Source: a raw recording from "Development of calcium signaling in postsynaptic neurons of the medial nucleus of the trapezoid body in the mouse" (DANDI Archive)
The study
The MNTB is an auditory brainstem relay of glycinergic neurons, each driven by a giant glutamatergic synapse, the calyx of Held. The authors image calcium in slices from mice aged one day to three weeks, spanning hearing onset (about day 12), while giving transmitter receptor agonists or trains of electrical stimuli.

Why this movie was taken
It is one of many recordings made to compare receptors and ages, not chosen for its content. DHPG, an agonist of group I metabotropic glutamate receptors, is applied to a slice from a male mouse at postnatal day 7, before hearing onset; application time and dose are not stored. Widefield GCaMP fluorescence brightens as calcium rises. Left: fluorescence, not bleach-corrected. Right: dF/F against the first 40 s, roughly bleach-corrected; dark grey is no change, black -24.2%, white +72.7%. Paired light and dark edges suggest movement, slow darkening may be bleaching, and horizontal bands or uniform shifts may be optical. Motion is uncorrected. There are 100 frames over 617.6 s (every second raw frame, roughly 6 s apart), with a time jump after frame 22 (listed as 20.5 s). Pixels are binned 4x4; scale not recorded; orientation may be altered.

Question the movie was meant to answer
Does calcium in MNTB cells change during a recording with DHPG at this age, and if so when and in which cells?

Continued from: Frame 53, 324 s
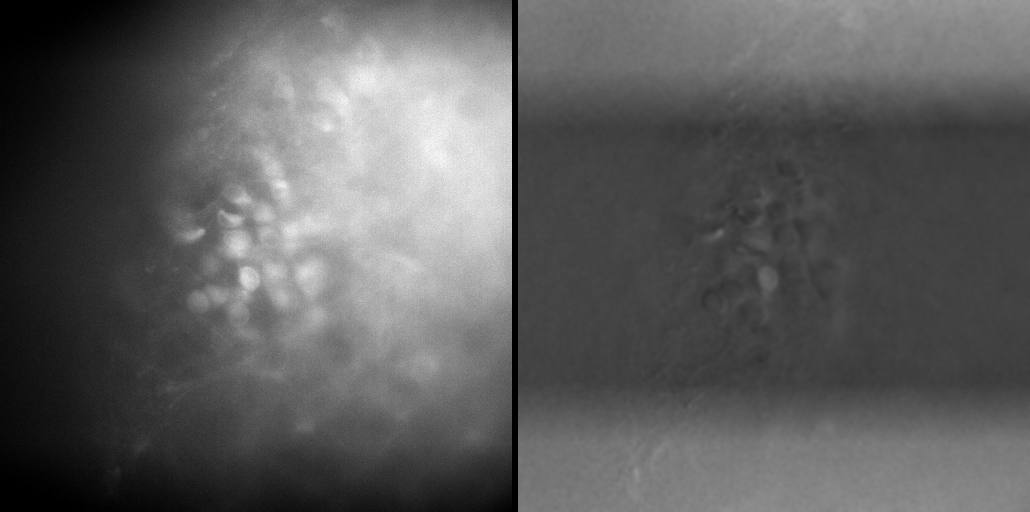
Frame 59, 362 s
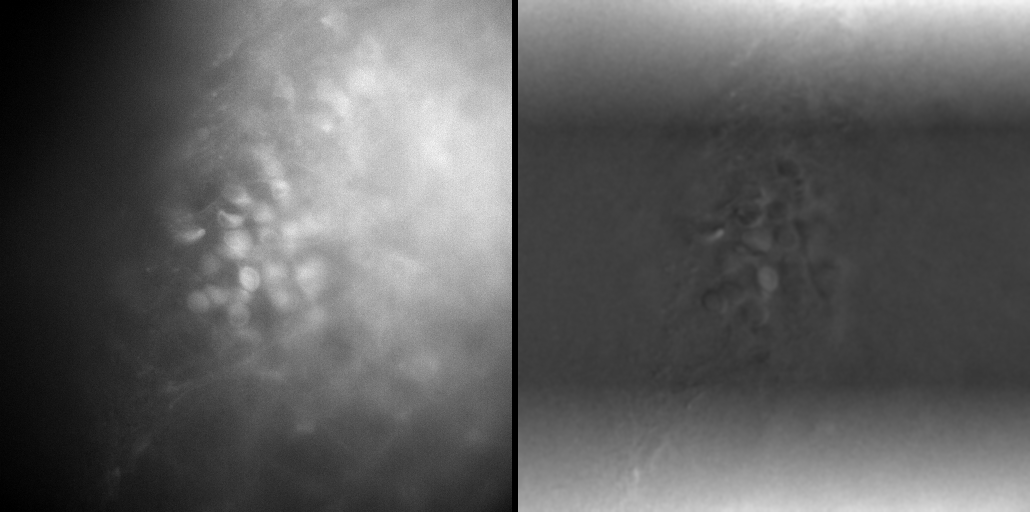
The responding neuron in the lower middle of the cluster is slowly clearing calcium. Its dF/F falls from about 11.7% at its peak to 8.7% at 362 s, while still filling the soma, more than 110 s after the rise began. The cell's outline stays sharp and in place, so a focus change explains the fall less well. A decline this slow, far longer than a spike transient, suggests that release or entry is waning only gradually while pumps clear calcium. Desensitising mGluR1/5, a draining ER store or slowing firing could each do this. Bleaching is too small to account for it.

The large middle soma above it holds near 5%, and the cell below the large inner soma has nearly recovered. No new neuron joins.

Between 324 and 362 s light falls by 1-2% across labelled and nearly unlabelled tissue alike. A shift shared by both is optical rather than a loss of calcium. It reverses the step that began after 131 s, so the two may bracket a change of solution, perhaps the DHPG itself, but nothing in the recording confirms that. The slice also seems to have settled, since the paired edges barely change.

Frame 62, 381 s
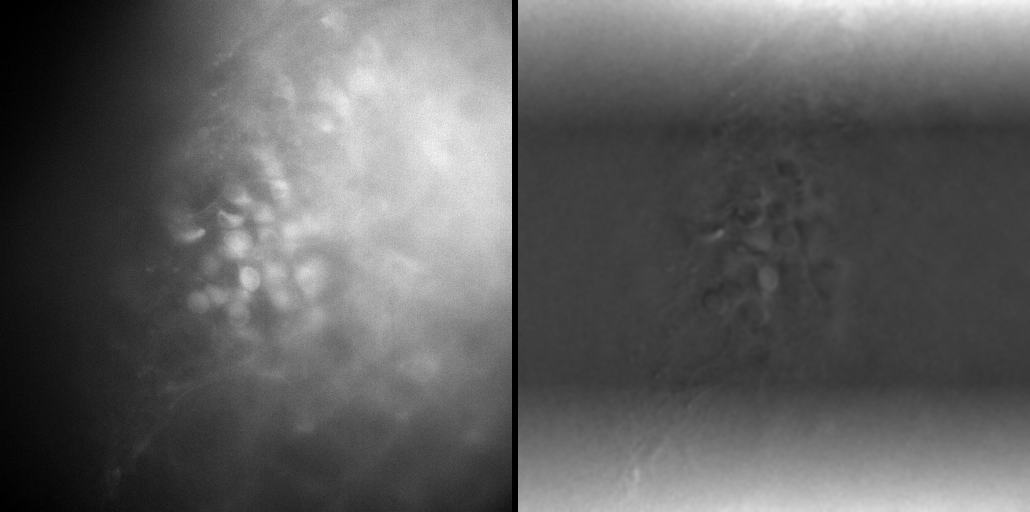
The responding neuron in the lower middle of the cluster goes on recovering, but slowly. Its dF/F slips from 8.7% at 362 s to about 8.2% at 381 s, roughly 130 s after the rise began, and still fills the soma. The fall is slowing, so release or entry must nearly match clearance, as continued mGluR1/5 signalling, repeated firing or impaired calcium extrusion could each allow.

The large middle soma above it keeps a steady gain of about 5%, so two cells, not one, remain raised. The other neighbours show only the established rims and paired edges, which barely change. At 368 s the outer bands are almost neutral, and tissue beyond the cluster is close to flat, with no obvious group of responding cells there. If DHPG has acted, its lasting effect on somatic calcium is sparse or too weak to see here; if not, these cells are active for another reason.

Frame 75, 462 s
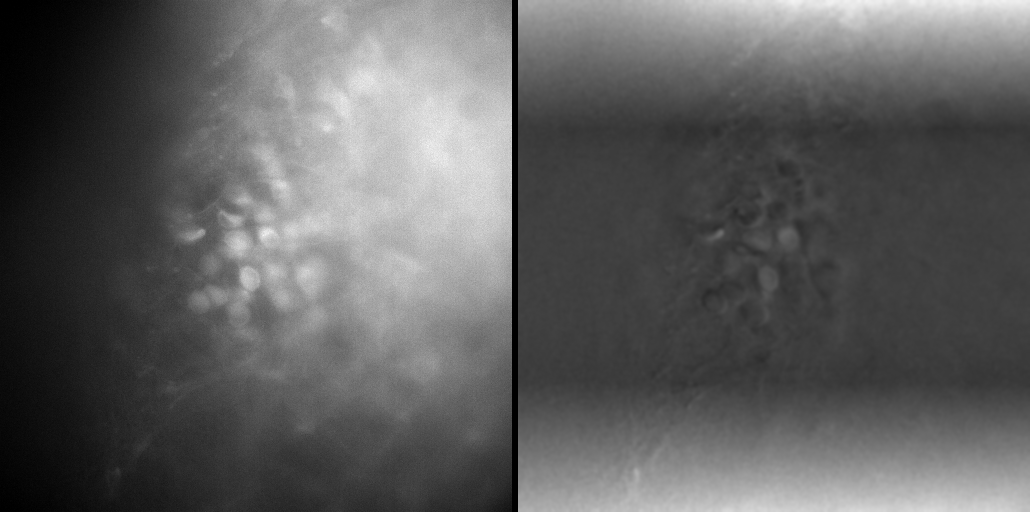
Another principal neuron, about two soma widths above the lower responder, now shows its own calcium rise. Its soma is only faintly outlined up to 405 s, fills weakly by 424 s (about 2%), climbs through 5.5% at 437 s and 9% at 449 s, and reaches nearly 11% at 462 s. It also brightens in raw fluorescence while nearby edges stay fixed, so displacement explains this poorly.

The lower responder has fallen to about 7.4% and has been level since roughly 410 s, two thirds of its peak. The large middle soma, which touches the new responder, holds at 5-6%. The two strong risers started nearly three minutes apart but share a gradual, soma-filling climb. That would suit mGluR1/5-driven ER release sustained by entry, if the cells differ in receptor number, store filling or depth in the slice. Independent firing remains equally open, as does failing calcium control. In neonatal cortical slices, calcium-loaded, GCaMP-filled neurons become more numerous with time after cutting [PMC11232372].

Most cells around them show no matching rise, so this is recruitment of single neurons rather than a population response.

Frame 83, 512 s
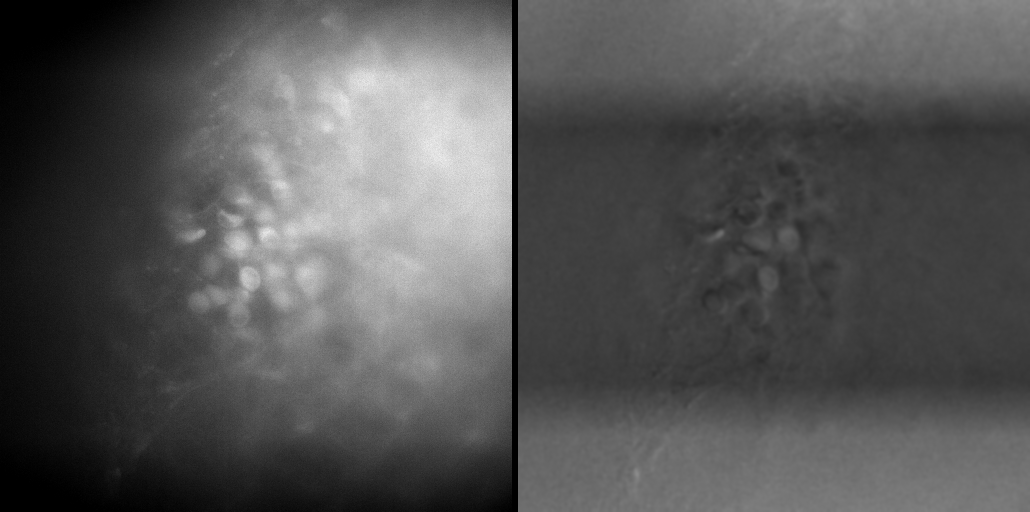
The responding principal neurons keep calcium above baseline, and no new cell joins them. The upper neuron has stopped climbing: its dF/F is highest, near 10.5%, from 462 to about 490 s and slips to about 9.6% by 512 s, while still filling the soma. Its rise took a few tens of seconds, so its recovery is much slower, as if release or entry is waning only gradually while pumps and ER uptake clear calcium.

The lower neuron stays level at about 7.4%, some 260 s after onset, and the large middle soma beside the upper one at about 6%. Calcium held up this long requires a continuing source. Persistent mGluR1/5 signalling with store-operated entry could supply it, as could ongoing firing or impaired extrusion in a stressed cell.

The established motion edges stay fixed and the other somata show no new filling, so drift does not explain the plateaus. Activity remains confined to single cells, without evidence of a shared DHPG response.

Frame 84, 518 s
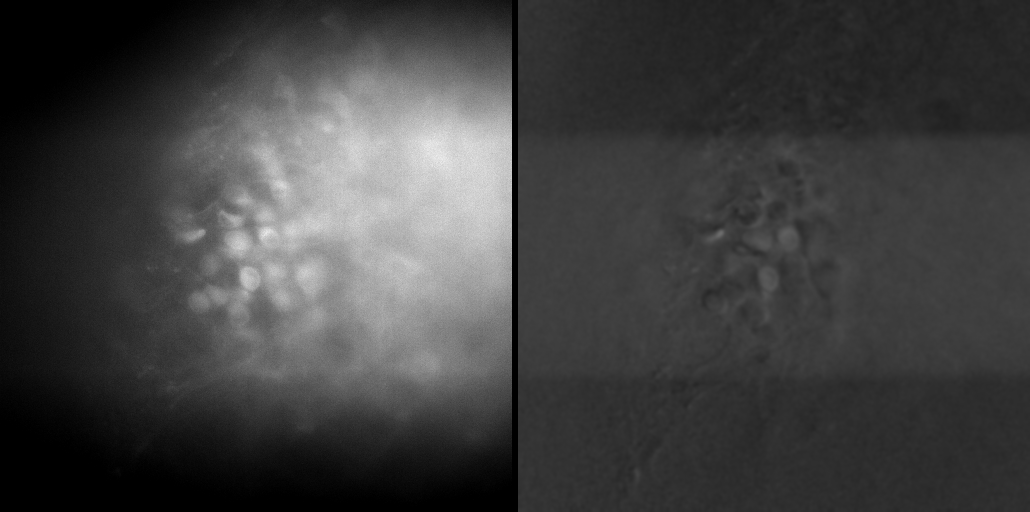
The upper, lower and large middle responding neurons keep calcium above baseline, and no new cell joins them. The gains still fill their somata; the lower cell and the large middle soma are unchanged, while the upper one slips only slightly, to about 9%. A spike-driven transient would probably have decayed long ago. Release or entry must therefore still nearly match clearance, now roughly 265 s after onset in the lower cell and about 100 s in the upper one. Lasting mGluR1/5 signalling, repeated firing or weakened calcium extrusion could each do this.

The outer bands turn dark across cells and background together, the optical flip again, while the central strip stays level, so there is no late population response to DHPG. The rimmed and crescent-shaped neighbours keep the same paired edges, with no new filling.

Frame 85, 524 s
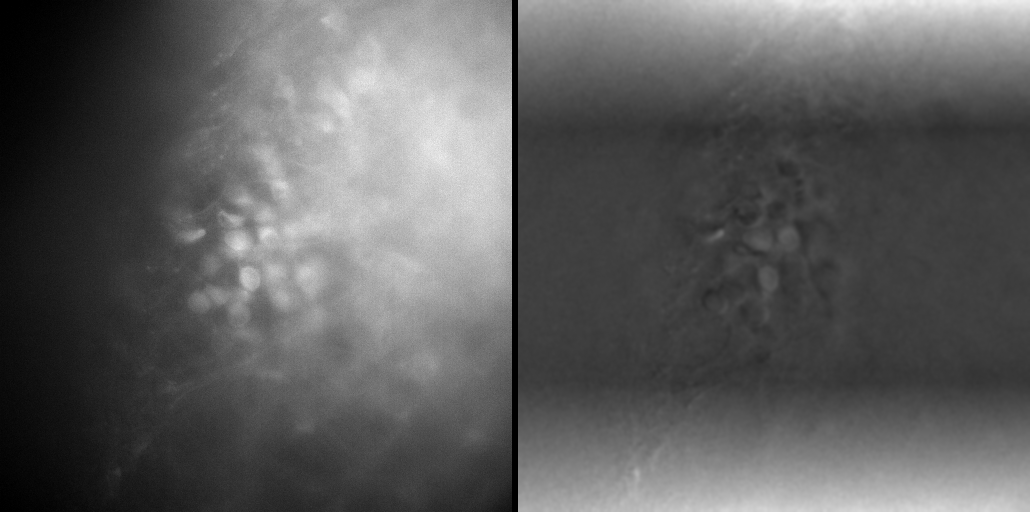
The large middle soma beside the upper responder starts a fresh calcium rise. Its gain, steady near 6% for minutes, steps to 7.3% within these 6 s, well beyond the sample-to-sample noise. It fills more of the soma while its dark lower edge stays put, so displacement does not explain the step. A further release of ER calcium on top of a raised level could do this, as could a burst of firing.

The upper and lower responders still hold calcium above baseline. The upper one continues its slow recovery, at about 8.7%, as clearance outpaces release or entry, and the lower one is level or slightly up at 7.8%.

Tissue beyond the cluster brightens strongly in straight bands that cross cells, fibres and background alike, while the central strip stays level. This is the optical flip, not a late DHPG response.

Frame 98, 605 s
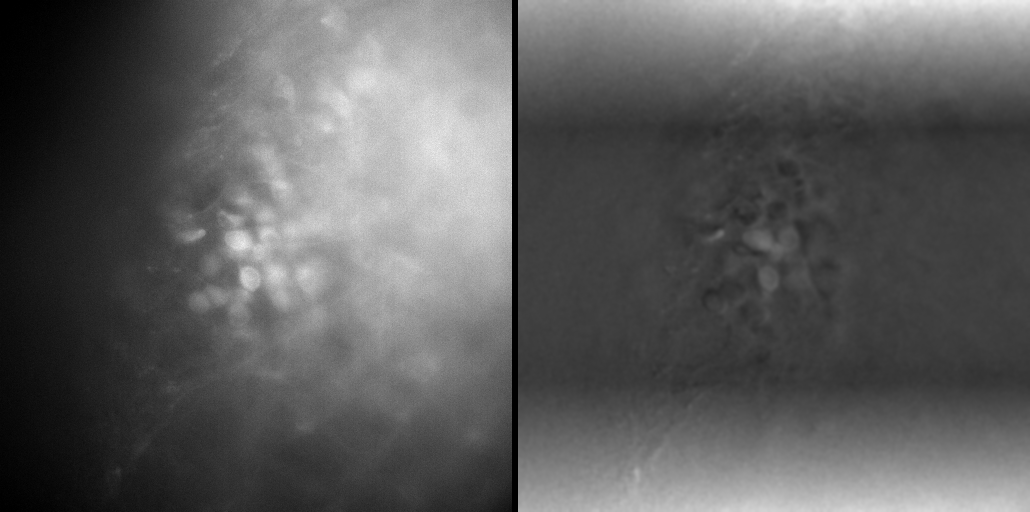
Calcium rises again in the large middle soma and then appears in its neighbours one after another. The large soma climbs from 7% at 524 s to about 16% at 561-574 s, the largest gain of the recording, and has fallen to 13% by 605 s. A small rounded body touching it, between it and the upper responder, rises from about 2% to 9% by 580 s. A further soma, on the inner side of the lower responder, lifts from about 540 s and gains some 6 points by 593 s. All three also brighten in raw fluorescence while nearby motion edges stay fixed.

The order runs from cell to adjoining cell, roughly one soma width every 10-30 s, too slow for spikes or synapses. A messenger passing between touching cells or through glia, or a substance released into the tissue, could do this, but independent events in close neighbours could line up by chance, and blur from the brightest soma adds to the nearest one.

The upper responder keeps fading, to about 7.4%, while the lower one rises again, from 7.4% to almost 10%. Opposite changes in nearby somata argue against shared drift or bleaching. Most cells outside this patch are unchanged.

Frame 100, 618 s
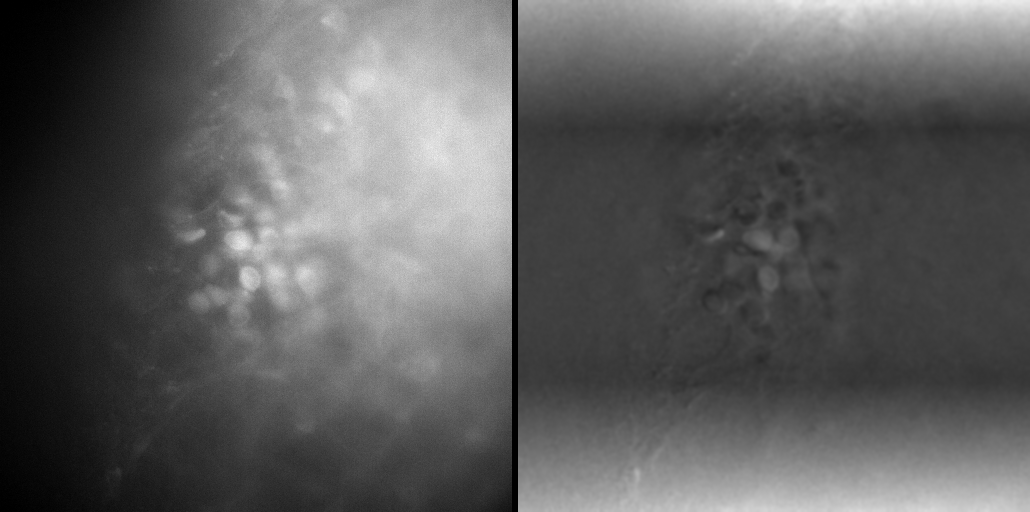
The responding principal neurons end the recording with calcium still raised, in different phases. The large middle soma is recovering, down to about 12.4% from its peak of 16%, and the upper responder beside it has slipped to 7%. The lower responder stays near 10% after its second rise, and the small body and the inner-side soma hold at about 8% and 5%. A blurred patch further inward, next to the large inner soma, has begun to gain, by about 2 points over these 13 s, so the cell-to-cell sequence may still be advancing.

Across the movie, calcium does change, in roughly a dozen cells or blurred patches at separate times. A first group was already climbing at 0 s and peaked at 62-87 s; others started near 81, 168, 187, 206, 250, 418, 524 and 540 s. Such slow, staggered events are compatible with ER release sustained by entry, with or without mGluR1/5. However, several began before any sign of a solution change, application time is unknown and there is no synchronous somatic response, so they cannot be assigned to DHPG over spontaneous release, firing or failing calcium control. Cells under the flickering bands remain unjudged.

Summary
MNTB principal neurons relay auditory timing as glycinergic inhibition, each driven by one calyx of Held. DHPG bypasses the calyx; mGluR1/5, present on MNTB neurons [PMC7674593], typically acts through Gq and IP3 to release ER calcium, with entry across the membrane sometimes prolonging the rise.

Calcium changed throughout, one cell or small group at a time. About six somata were already climbing at 0 s, most reaching 3-4% dF/F by 62-87 s before easing. Blurred patches followed from about 81 s, a diffuse one at 168-187 s (5%) and a soma below the large inner one at 187-225 s (5.5%); these recovered over one to two minutes.

Stronger gains came later. The large middle soma rose from about 206 s to 7%, the lower-middle cell from 250 s to 11.7%, and the upper cell from 418 s to nearly 11%. The large middle soma rose again from 524 s to 16%, followed by two adjoining cells. Slice drift made paired edges, but not these soma-filling gains.

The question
The movie answers this partly. Calcium does rise, in about a dozen cells or blurred patches of the visible cluster, asynchronously and from the first seconds onward. The 69 s frame shows the first group, 237 s the soma below the large inner one, 312 s the lower-middle cell, 468 s the upper cell, and 568 s the large middle soma at its peak.

DHPG is not shown to be the cause. A step in light over labelled and nearly unlabelled tissue, from after 131 s until 324-362 s, may mark the solution; other DHPG recordings at P7-8 show similar steps. If so, the first group preceded DHPG and the last risers followed its washout. A brief extra brightening of the labelled haze, peaking at 162-168 s, is the best candidate for a DHPG response, but a lamp change is not excluded. In an NMDA recording from the same mouse, one soma climbed slowly by about 7% before the field-wide rise, so such events can occur without DHPG. Cells under the optical bands cannot be judged.

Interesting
1. From 524 s the rises pass from the large middle soma to a small body touching it, then to a soma about one width further in, and perhaps to another beyond it by 618 s, roughly one soma every 10-30 s. A messenger spreading between cells or through glia might explain this; chance and blur are possible. Confidence is low with one sequence. Test: repeat recordings against shuffled cell positions, with gap-junction block and confocal sectioning.

2. Events last from one or two minutes to over six, and two cells rise a second time before recovering. In striatal neurons, spontaneous events driven by mGluR5 and IP3 receptors last up to about 300 s, with store-operated entry [PMC6927941]; P7 MNTB neurons might do the same. I am fairly confident of the time course, not its cause. Test: longer drug-free baselines, then mGluR1/5 antagonists, tetrodotoxin, ER depletion or calcium-free solution.

3. The later gains are larger and less complete in recovery than the early ones. This may reflect stress: in neonatal cortical slices, calcium-loaded neurons are most common near the cut surface and increase with incubation [PMC11232372]. Confidence is low, because focus and haze also set the size of the signal. Test: a viability dye and depth-resolved imaging of the same cells.

